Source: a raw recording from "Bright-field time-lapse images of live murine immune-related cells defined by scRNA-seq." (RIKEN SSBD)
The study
The depositors filmed single live mouse cells, isolated each with an automated cell picker and profiled it by single-cell RNA sequencing, which gave its type. One set covers three cell lines (T cell, leukemia, hematopoietic progenitor), imaged as a mixture (inferred from the file name); another covers primary blood CD4+ T, CD8+ T and B cells.

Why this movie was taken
It is one of many recordings pairing a live cell's appearance with its sequenced type, and was not chosen for any event. This cell was assigned to the leukemia line. No treatment, stimulus or control is recorded; medium, temperature and substrate are unknown. Label-free bright field, one focal plane, 20x objective, inverted microscope; grey levels are optical contrast and depend on focus. 30 frames, 1 min apart, 0 to 29 min. The field is 32 x 32 µm, enlarged 4x (0.08 µm per pixel as shown), with fixed contrast and no frames dropped or averaged. The crop appears re-centred on the cell in each frame (inferred), so travel across the dish cannot be read.

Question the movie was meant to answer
No specific question is recorded; what do the cell's outline, surface and internal texture look like over 29 min, and do they change?

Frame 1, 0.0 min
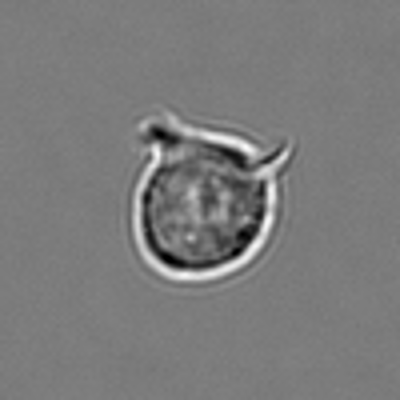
This is a single mouse leukemia-line cell, a blood-lineage cell that normally grows in suspension or only loosely attached. A thin actomyosin cortex under its membrane pulls it toward a sphere, and local actin polymerisation can push out ruffles, folds or spikes where that cortex yields or is remodelled. In leukocytes generally, a large nucleus fills much of the cell and leaves a narrow shell of cytoplasm. With no stimulus recorded, the movie tests only what this surface and interior do unprompted over half an hour, in a cell later typed by its RNA.

At the start the cell is asymmetric. Its body is about 11 µm across and smoothly rounded over most of its circumference, as expected of a tensed cortex. One side is flattened, with a blunt, knobby projection at one corner and a thin, tapering one at the other. These are probably actin-driven ruffles or membrane folds, the thin one perhaps a sheet seen edge-on; a single frame cannot say whether they are growing or retracting, or whether this side leads migration. A sharp, continuous edge and a mottled interior without large vacuoles or blebs suggest an intact, probably living cell. The mottling mixes nucleus and organelles, so the nuclear boundary cannot be placed securely without a label.

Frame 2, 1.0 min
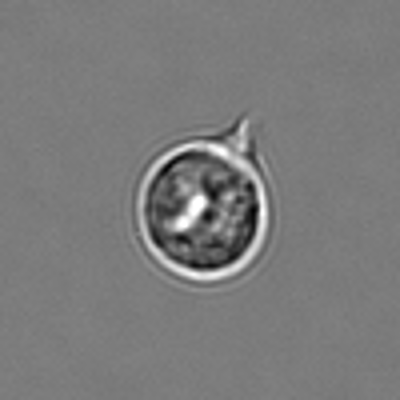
Within one minute the cell has gone from flat-sided to nearly round. The knobby projection is no longer visible, the flattened side has become convex, and a single pointed, broad-based projection about 3 µm long remains. Retraction of the folds by actin disassembly and cortical tension could do this in a minute: in crawling neutrophil-like HL-60 cells, free actin-rich sheets last only about 60 s from first appearance to disappearance (PMC5614560). The surviving point may be the earlier thin projection reshaped, or a new one; one-minute sampling cannot tell.

The interior has changed as much as the edge: a bright, bar-like feature about 3-4 µm long now crosses the middle, with stronger contrast around it. Such a wholesale change suggests that a loosely held cell also rolled or shifted in focus, which could hide folds above or below the focal plane. The bar could be a nuclear cleft or an optical effect of overlapping organelles; without a DNA label it is not evidence of mitosis. The edge remains continuous, with no blebbing.

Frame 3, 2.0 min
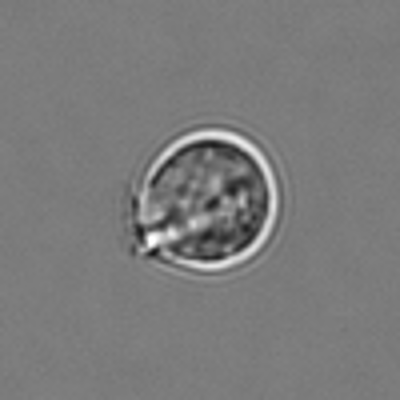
The cell keeps its active or folded surface confined to one small patch, but that patch now lies almost opposite the pointed projection of a minute ago, which is no longer visible. The rest of the cell stays round at about 11 µm, so cortical tension still holds its overall shape. At the disturbed edge the smooth rim is interrupted and slightly flattened, and a bright, beaded streak runs about 6 µm inward.

Because this streak resembles the earlier central bar and now meets the edge, the bar was more likely a ruffle or membrane fold lying over the cell than the nuclear cleft I suggested. The simplest explanation is that the loosely held cell rolled, carrying the fold to its side and the point out of view. Retraction of one projection and actin-driven growth of another within the minute would look similar. The interrupted rim probably reflects folded membrane out of focus, since nothing visibly spills out and the cell does not swell.

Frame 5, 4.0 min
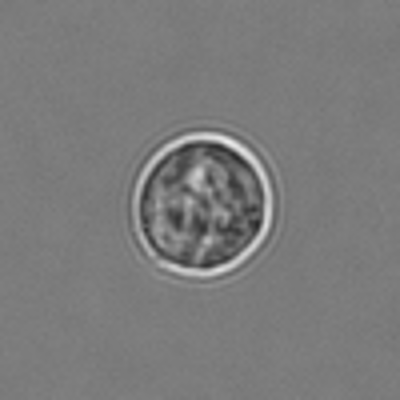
The cell has lost its visible projection and become almost spherical, so its contractile cortex now appears to hold the whole visible circumference. By 3 min the rim has closed where the disturbed patch was, and the bright beaded streak is gone from both the edge and the face of the cell. The cell remains round at 4 min, still about 11 µm across. However, the rim stays faintest on the side where the patch stood, with a slight step and a gentle flattening there, so the site may not be fully erased.

Actin disassembly and cortical tension probably drew the fold back in. I favoured rolling at 2 min, but that alone is now less persuasive, because the fold has not clearly reappeared elsewhere; it could still lie above or below the focal plane. The closed rim and steady size support an intact cell rather than a ruptured one.

The interior mottling still rearranges between 3 and 4 min, with a short, faint streak near the edge. Turning of the cell, organelle movement or a small focus change could each explain this.

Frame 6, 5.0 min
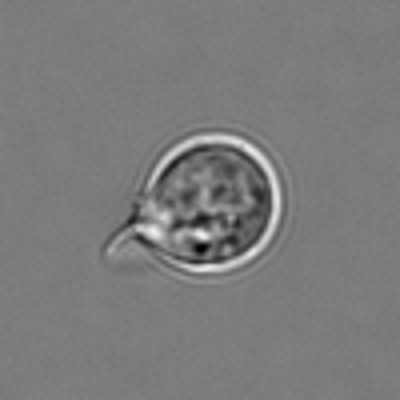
The cell's surface is disturbed again on the side where its patch stood at 2 min: within a minute, a curved, tapering process extends about 4 µm there, while the rest of the body stays round at about 11 µm. The two sites agree to within about 20°, and the rim between them in time was the faintest part of the edge, so this cortex was probably marked throughout, either ready to regrow a protrusion or still carrying a fold out of focus.

The membrane is drawn into a cone at the base, with small irregular folds beside it, so the process appears continuous with the cell rather than stuck-on debris. Actin polymerisation could build this in a minute, or a loosely held cell could have rocked a hidden fold back into view. A faint haze beside the process hints at a thin sheet seen partly edge-on, perhaps a ruffle; a trailing tail is also possible, since direction of travel cannot be read.

The interior now looks lopsided, with coarse, high-contrast structures toward the process and finer mottling on the far side. Organelles or vesicles may be crowded beside an off-centre nucleus, but overlying folds could give the same contrast.

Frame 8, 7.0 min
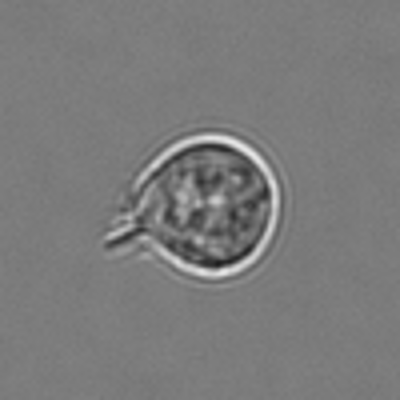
The cell now keeps its projection on the same side for three consecutive minutes, on the site also used at 2 min, which points to a lasting polarity. At 6 min only a stub of about 2 µm shows there, and the nearby rim is thin and roughened. By 7 min a straight process of about 3 µm extends again, with a fainter strand beside it. Actin-driven retraction and regrowth at one marked site could do this, but so could a rocking cell that foreshortens one persistent fold and tilts part of its edge out of focus.

The body has become a teardrop, its flanks converging on the process base, so the deformation now involves the nearby cortex as well as a thin fold. Contraction into a tail-like uropod, or tension on an attached process, could produce this shape; without travel or an adhesion marker, neither is established.

The coarse structures beside the process vanish by 6 min and do not return, so the stable organelle cluster I suggested at 5 min now looks less likely than overlying folds or a passing arrangement. The still-rounded far side and absence of blebs fit an intact cell.

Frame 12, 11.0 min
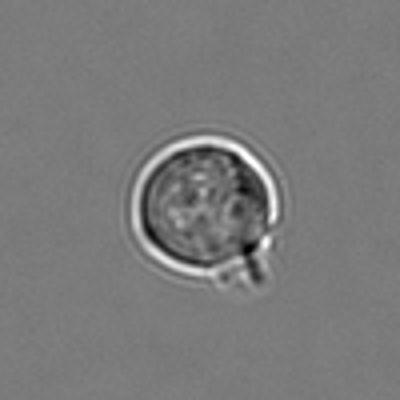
The cell keeps its disturbed surface on one side until 10 min, then shows it about a quarter-turn away. By 8 min the teardrop is round again, with only a small knot where the process stood. The rim there is frayed over several micrometres at 9 min and nearly closed at 10 min, leaving a blunt corner. By 11 min a stubby process of about 2 µm, with a smaller knob beside it, interrupts the rim elsewhere.

The polarity at this site was therefore more than a flicker. From 5 to 10 min the disturbance stayed within about 30° of one place, and the patch of 2 min lay there too, although the cell looked closed in between. Free tumbling would hardly hold a patch so steady, so a marked stretch of cortex or a loose attachment that limits turning is more likely for this period; neither has a marker here. The interior mottling still changes each minute beneath the fixed site, so rearranging contents or rocking in depth must be added.

The change to a new site at 11 min ends that polarity. Actin could build new folds within a minute, or the cell may have come loose and turned. The body remains about 11 µm across, without evident swelling.

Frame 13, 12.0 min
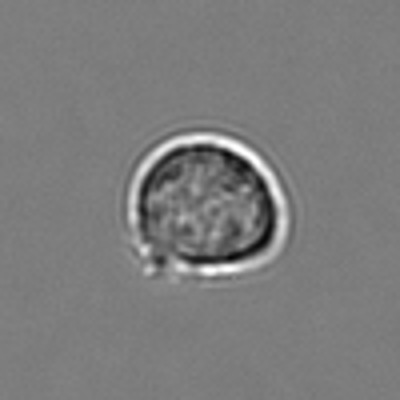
The cell again shows a single disturbed surface patch, about a quarter-turn around its edge from where it was a minute ago and back near the side it used until 10 min. The 2 µm process is gone, its former site is closed by a smooth rim, and the new site has only a cluster of small knobs in a frayed gap about 2-3 µm wide. One site closing as another opens could be a cell that turned and turned back, or retraction and fresh actin-driven folding at a cortical site used before. The mottling cannot be matched by a simple turn in the plane.

The body has also changed shape and broadened, to roughly 12 by 11 µm, with one long side flattened next to the patch and a bulge at that side's far end. Its projected area rises by about an eighth in this minute. An in-plane turn alone cannot do this, so either the cortex has deformed, perhaps flattening the cell as well as drawing it out, or a non-spherical cell has tilted to show a broader profile. The bulge has a smooth, full rim and mottled contents rather than the clear dome of a typical bleb.

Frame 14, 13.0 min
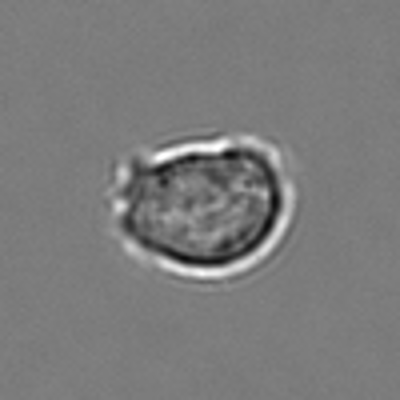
The cell is elongating and tapering toward its knobby patch, so the deformation begun a minute ago now involves the whole body. It measures about 14 by 10 µm, and two straightened flanks converge on a blunt end capped by two or three small knobs, recalling the teardrop of 7 min. The projected area has risen again and is now about a quarter larger than at 11 min, so this is more than a rearrangement of one outline. Uneven actomyosin contraction that squeezes the cell longer and flatter could do this within two minutes; a non-spherical cell tilting to show its broadest face would look the same, and a volume change cannot be excluded without cell height.

The patch lies about a sixth of a turn from its previous site, yet the interior mottling is best matched with almost no turn. A cortical disturbance that moves or is rebuilt along the edge therefore fits slightly better than a patch carried by a turning cell. At the opposite, broad end, a low shoulder about 3 µm wide now rises from a step in the rim. This may be a small protrusion or bleb, or an out-of-focus edge. The cell now has two distinct ends, but a front and uropod cannot be assigned without its direction of travel.

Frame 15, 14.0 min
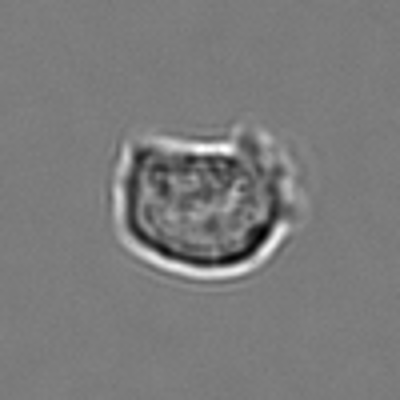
The cell has swapped its active or folded surface to the opposite end and enlarged it. The knobby tip of a minute ago is gone and a continuous rim closes that end, while a ragged frill about 8 µm long and 1-2 µm deep lies over the broad end, where only a low shoulder stood. This frill is probably ruffled membrane, its uneven contrast fitting folds at several heights; a cluster of small blebs is less likely but possible.

Because the frill sits where the shoulder was, actin-driven spreading there while the knobs retracted is the better reading. A half-turn of the whole cell would have carried its contents round as well, but the mottling again matches best with almost no turn, which modestly argues against it.

The body has lost its taper and become D-shaped, with one flat side about 8 µm long ending in a sharp corner, as at 0 min. Uneven cortical tension could cause this, or a tilted profile. The outline remains about a quarter larger than at 11 min, even allowing for the frill at its edge. The smooth remaining rim argues against lysis, but flattening, tilt and a true volume change cannot be told apart in one focal plane.

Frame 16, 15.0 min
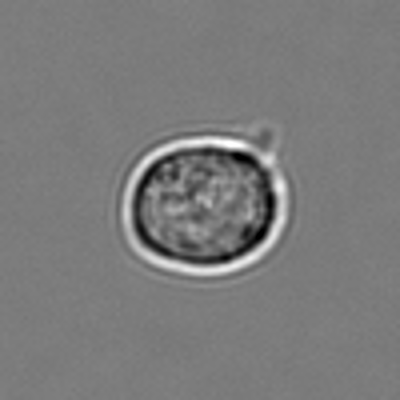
The cell has drawn in or hidden most of its frill and returned to a smooth oval, about 12 by 10 µm, within one minute. A faint tuft about 2 µm long remains, joined to the rim at a small bright point, with slight unevenness in the rim beside it. The tuft lies within the frill's former span, so the simplest reading is local retraction: actin disassembly and cortical tension probably pulled back most of the ruffle and left a remnant. Rolling the frill above or below the focal plane would leave a similar view.

The flat side and sharp corner have also bulged out into an even curve. A cortex regaining uniform tension could do this, as after the teardrop at 7 min, though a tilted profile remains possible. This quick recovery makes the shape at 14 min a transient deformation rather than lasting damage, and weakens the case for blebbing cell death. The interior mottling has rearranged again, without a placeable nucleus.

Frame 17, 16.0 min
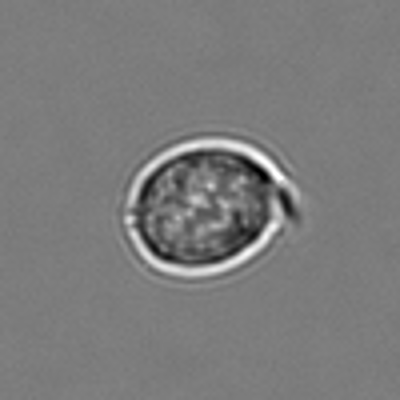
The cell again shows a distinct surface process, about 3 µm long, roughly an eighth-turn around its edge from the tuft of a minute ago, where the rim is now smooth. The process sweeps off one flank almost tangentially, like a flap, and the rim beneath it is faint over 2-3 µm. It is probably a membrane fold or thin sheet seen near edge-on. Fresh actin-driven extension could build it in a minute, but a modest roll could also bring the old frill into profile, so my reading at 15 min that most of the frill had retracted is less secure.

The flanks now converge on the flap, making the oval slightly lemon-shaped at similar size. Local contraction or a tilted profile could explain this. Nearly opposite, a small bright knob interrupts the rim. This second site argues against a single disturbed patch, although whether it is a tiny fold, bleb or attached vesicle is unclear. The interior has rearranged again, but shows no sign of lysis.

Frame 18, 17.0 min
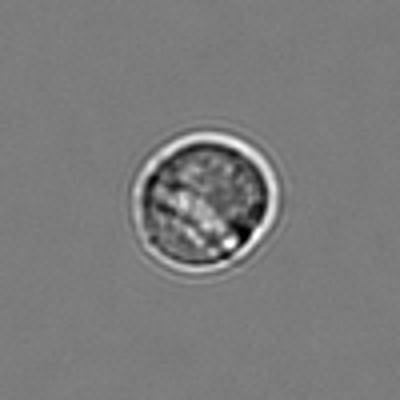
The cell has rounded up again, to about 11 µm across, and its flap and opposite knob have left the rim, which is now closed all the way round. Its projected area is back to what it was at 11 min, about a quarter below the peak at 14 min, so the broad, elongated form that began at 12 min was a reversible episode of about five minutes. A recovering cortex or a tilted cell turning back could both end it; lasting swelling could not.

At the same time a beaded band about 7 µm long, edged by dark streaks, appears across the cell's face and ends near the rim in a bright spot about 1 µm wide. The band recalls the bar and streak of 1-2 min, so it is probably a ruffle or fold lying over or under the body. Loss of projections from the profile just as a band appears on the face favours rolling over simple retraction, although retraction plus rearranged organelles could look alike.

A long fold crossing the cell could also have shown its two ends as the flap and knob, so my claim at 16 min that two sites argue against one patch is weakened. The bright spot may be a curled fold, vesicle or lipid droplet. Slight rim flattening beside it suggests local cortical unevenness, without blebbing.

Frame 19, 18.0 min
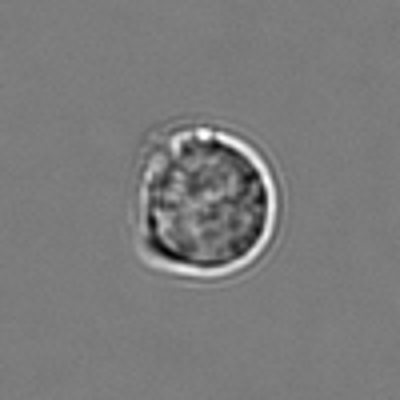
The cell again turns a disturbed surface into profile, swapping its closed round outline for a D shape within a minute. One side is flattened over about 7 µm, with a faint rim. At one end of it the rim breaks and hooks inward across a gap of about 1-2 µm, and the other end is a blunt, soft corner. The band across the cell's face is gone, so a roll that carried this fold to the edge fits well, as at 2 min, although retraction and new actin-driven folding could look similar.

A flat side ending in a corner also appeared at 0 and 14 min, which slightly favours a lasting asymmetry seen from changing angles over a new deformation each time. A dark crescent separates the corner from the mottled interior, so the corner may be a thin, organelle-poor margin.

A bright spot about 1 µm wide now sits in the rim near the gap, possibly the one seen at 17 min, but it cannot be tracked. The gap is probably folded membrane out of focus, as the cell's size holds.

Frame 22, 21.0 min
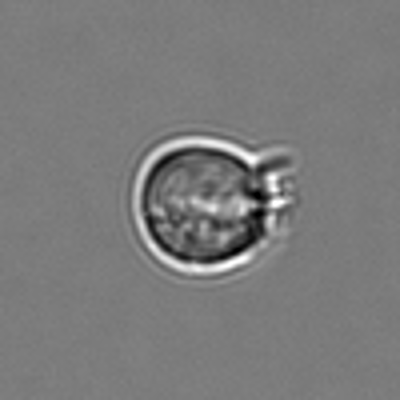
The cell is building or exposing its most prominent surface specialisation so far, always at one end. At 19 min it tapers to an open-rimmed point with one straight flank. By 20 min it is a teardrop about 12 µm long, drawn into a stout, dark-cored stalk of about 3-4 µm. By 21 min the body is round again, about 10.5-11 µm across, and a ragged frill some 6-7 µm wide and 3 µm deep, with several finger-like folds, stands about a quarter-turn away.

Stalk and frill project to similar heights, so they may be one folded sheet seen edge-on and then broadside as the cell rolled. Retraction and fresh actin growth elsewhere could match. The body's rounding suggests relaxed local tension, or a teardrop viewed from another angle.

A bright band now crosses the face toward the frill's base. Band and frill can therefore coexist, which weakens my 17 min argument that the band meant a fold had rolled out of profile. The rest of the rim stays smooth, without swelling.

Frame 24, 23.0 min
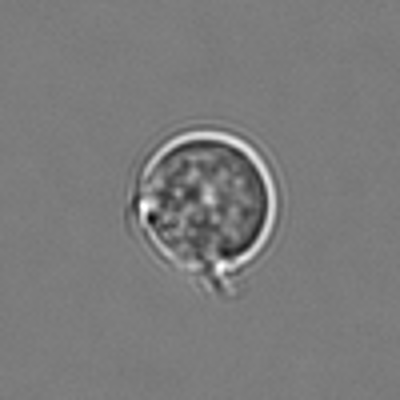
The cell draws in or folds away its large frill within a minute, then shows two small disturbed sites on an otherwise round body. At 22 min a compact bright knot about 1-1.5 µm across, with a roughened rim beside it, replaces the frill about a sixth of a turn around the edge. By 23 min a thin process of about 2-3 µm stands a little further round in the same direction. These steps fit a turning cell carrying one patch, but the bright patches on its face did not visibly turn with it, so rigid in-plane rotation is unlikely to be the whole story. Actin disassembly at the frill, followed by new local growth, remains plausible.

A bright-dark knob now breaks the rim about a quarter-turn from the process, with thinner rim between them. They could be the two ends of one fold, as I proposed for 16 min, or separate sites; the knob could also be a vesicle. The body stays about 11 µm across, so cortical tension still keeps it round without evident swelling.

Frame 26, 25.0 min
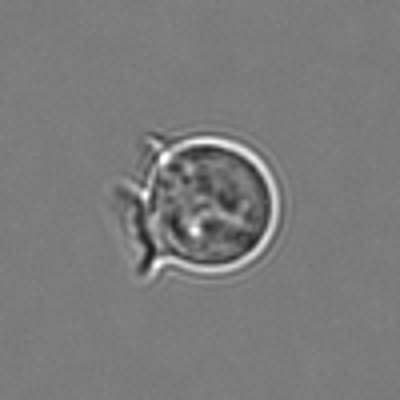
The cell now displays its widest membrane frill so far, only a minute after looking almost smooth. At 24 min the process and knob have left the profile and the rim is closed, though thin on that side, but a bright streak runs inward from the edge and a faint fan-shaped haze extends about 3 µm beyond it. The haze is probably a thin sheet out of focus, so this smooth outline need not mean full retraction. That makes retraction of the large frill at 22 min less secure than I implied.

By 25 min, folds span about 11 µm along one side and reach about 3 µm out: a wavy sheet between two prongs, plus a smaller separate spike. They lie further around the edge in the same direction the patch has been moving since 21 min. The rim curves smoothly into the outer corner, showing that the sheet is continuous with the cell. The mottling inside matches best with little or no turn between 24 and 25 min, so the cell did not simply rotate in the plane. Spread of actin-driven ruffling along the cortex, or a sheet tilting up into focus, fits better. The cortex beneath is flattened but the rest stays round, suggesting local remodelling without swelling.

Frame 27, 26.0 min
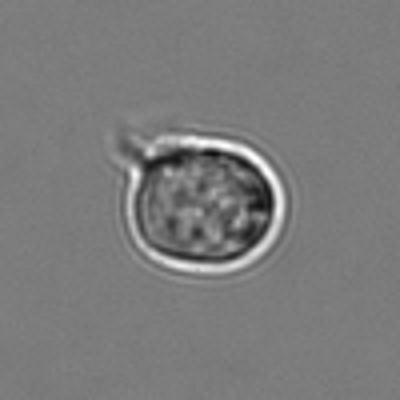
The cell swaps its broad frill for a single narrow process within a minute, and the rim where the sheet stood is now smooth and closed. What remains is a dark-cored stalk about 2.5-3 µm long near the former small spike, with faint haze beyond it and a thickened, uneven rim for about 3 µm along one side.

This completes a directional pattern. Since 18 min the main disturbed site has advanced around the edge in one sense or held still, never gone back, covering nearly a full turn in eight minutes at about 40° per minute, or about 4 µm of rim. A cell rolling steadily could carry one fold this way, alternately edge-on and broadside. Yet where the mottling could be matched, at 21-22 and 24-25 min, it did not turn with the site, which favours ruffling that propagates along the cortex. Lateral waves that travel around the circumference are known in spreading cells (PMC3914813), and free leukocyte sheets last about a minute (PMC5614560), so each frame could show a new one.

The body has become an oval of about 12 by 10.5 µm, its flattened side now convex, and its projected area rises by almost a fifth. Flattening or tilt of a non-spherical cell, as at 12-16 min, could explain this; without cell height it is not evidence of swelling. The smooth remaining rim fits an intact cell.

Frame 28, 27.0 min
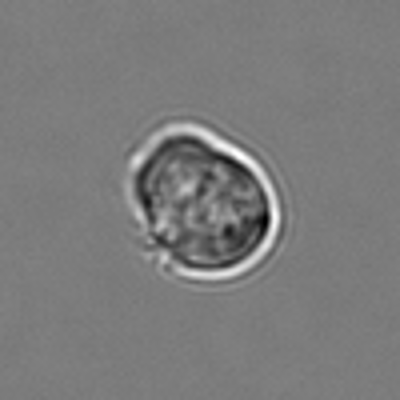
The cell now remodels or reorients its body as well as its surface: the stalk of a minute ago is gone, and a low, broad lobe about 6 µm wide bulges from that end, set off on one flank by a shallow dent. About a quarter-turn from the stalk's site, a few small knobs interrupt the rim over 2-3 µm, probably short folds, with a faint, flattened edge between them and the lobe. These knobs lie backward along the path the disturbed site had followed since 18 min, so that steady advance has ended or a second site has opened.

A lobed outline cannot come from an in-plane turn of the previous oval. Uneven cortical contraction could indent one flank and let the neighbouring cortex bulge, while actin disassembly retracted the stalk. A non-spherical cell tumbling out of plane could also reveal this profile. A flattened side with knobs at one end and a bulge at the other was seen at 12 min, which modestly favours a recurring or lasting asymmetry.

Mottled contents extend into the lobe behind a continuous rim, unlike a clear bleb, and a size similar to that at 26 min argues against further swelling.

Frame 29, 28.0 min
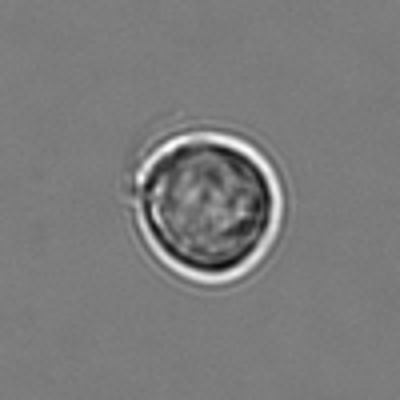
The cell rounds up again within a minute, losing both the lobe and the dent in its flank, so a contractile cortex once more appears to hold nearly the whole circumference. The interior mottling is matched unusually well across this minute, with almost no turn, so the cell kept its orientation while its outline changed. Redistributed actomyosin tension is therefore a better explanation for this rounding than a tumbling non-spherical cell, though a slight tilt cannot be excluded. A diameter of about 11 µm argues against swelling, and the lobe's disappearance makes it a transient bulge rather than progressive damage.

The knobs are gone from their former site, which a smooth rim now closes. About a sixth of a turn away, toward the former lobe, the rim narrows or breaks over about 1 µm beside a faint stub. Because the contents did not turn by a sixth, local retraction of one fold and growth or exposure of another is more likely than one patch carried round. A very faint arc outside the neighbouring rim may be a thin sheet out of focus, so full retraction is not established.

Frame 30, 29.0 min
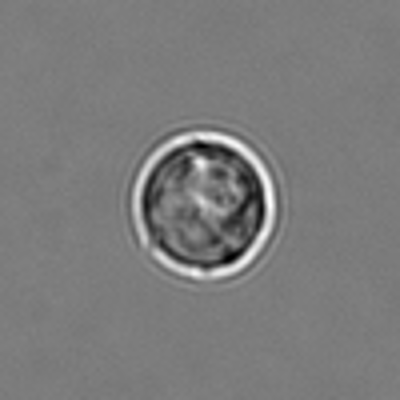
The cell stays round at about 11 µm and shows the least disturbed profile it has had for several minutes, so cortical tension now appears to hold nearly all of its circumference. The stub and faint outer arc are gone and their site is closed. About an eighth-turn away, the rim is broken for roughly 1 µm, its ends slightly out of line, probably where a small fold meets the edge.

A bright spot about 1 µm wide and an oblique streak now cross the cell's face, as at 17 min. Rolling of a fold over the body fits, but retraction plus rearranged organelles could look alike. The dark region near the opposite flank did not shift by a matching eighth-turn, which argues against simple in-plane rotation.

Over 29 min, this cell repeatedly deformed and rounded up with a largely smooth rim, without evident lysis or division. Its projected area was not constant: it rose by about a quarter at 12-14 min and almost a fifth at 26 min, and fell back each time, so no swelling lasted. The disturbed site held one side up to 10 min, then moved, advancing steadily around the edge from 18 to 26 min. Actin remodelling travelling along the cortex and tumbling may both contribute; one focal plane each minute cannot apportion them.

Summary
This leukemia-line cell appears to balance a contractile cortex, which draws it toward a sphere, against local membrane folds or ruffles that probably contain actin. The body was about 11 µm across at 0 min, flat on one side with two projections. It looked nearly spherical by 4 min, formed a teardrop with a 3 µm process at 7 min, and was round again at 8 min. It elongated to about 14 by 10 µm at 13 min, became D-shaped with a frill at 14 min, and was a smooth oval at 15 min. Larger frills appeared at 21 min and, about 11 µm wide, at 25 min; only a narrow stalk remained at 26 min. A broad lobe at 27 min was gone at 28 min, and the cell ended round. The disturbed site was not random: it held one side at 2 and from 5 to 10 min, jumped about between 11 and 14 min, and from 18 to 26 min advanced around the edge in one direction by nearly a full turn, about 40° per minute. Ruffling that travels along the cortex and rolling of a loosely held cell could each move it. Projected area rose by about a quarter from 11 to 13-14 min and by almost a fifth from 25 to 26 min, then fell back. No division, lysis or lasting swelling was visible.

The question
The movie answers this partly. It clearly shows that the outline changes, from flat-sided (0 min) to teardrop (7 min), elongated (13 min), oval (15 min) and round (23 and 29 min), usually within a minute or two. The surface is mostly smooth, with local processes, knobs or frills (0, 7, 21, 23, 25 min) that sometimes leave the profile almost entirely (4, 29 min). The interior is mottled and rearranges between most frames, at times crossed by bright bands (1, 17, 21, 29 min), with no placeable nucleus. In a few steps (12-14, 21-22, 24-25, 27-28 min) the mottling can be matched, and it did not turn while the edge site moved, so in-plane rotation does not explain those changes. What the movie cannot settle is how much of the rest is true remodelling and how much is rolling in depth or focus. One cell cannot show whether these features distinguish leukemia cells.

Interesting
1. The disturbed site circles the edge from 18 to 26 min. I am fairly confident of the direction, less so of the cause. Lateral waves around the circumference are known in spreading cells (PMC3914813), but steady rolling could look similar. Fast three-dimensional imaging of a membrane dye and live actin reporter, with a surface bead marking rotation, would separate these.

2. Stalks and frills exchange within a minute (20-21, 25-26 min). Free sheets of neutrophil-like HL-60 cells last about 60 s (PMC5614560), so each frame may show a new one; one sheet seen edge-on, then broadside, remains possible. Acute Arp2/3 inhibition would test whether these folds need branched actin.

3. The body repeatedly deforms and recovers (7-8, 12-17, 26-28 min), twice with a larger projected area. From 27 to 28 min the contents kept their orientation, which favours real cortical deformation there; elsewhere tilt is as likely. Volume imaging with a myosin reporter, with and without myosin inhibition, would test for pulsed contractility or flattening.

4. Bright bands cross the face at 1, 17, 21 and 29 min, sometimes as projections leave the profile. They could be folds overlying the body, organelles or a nuclear cleft; low confidence. Membrane and DNA labels in confocal stacks would decide.

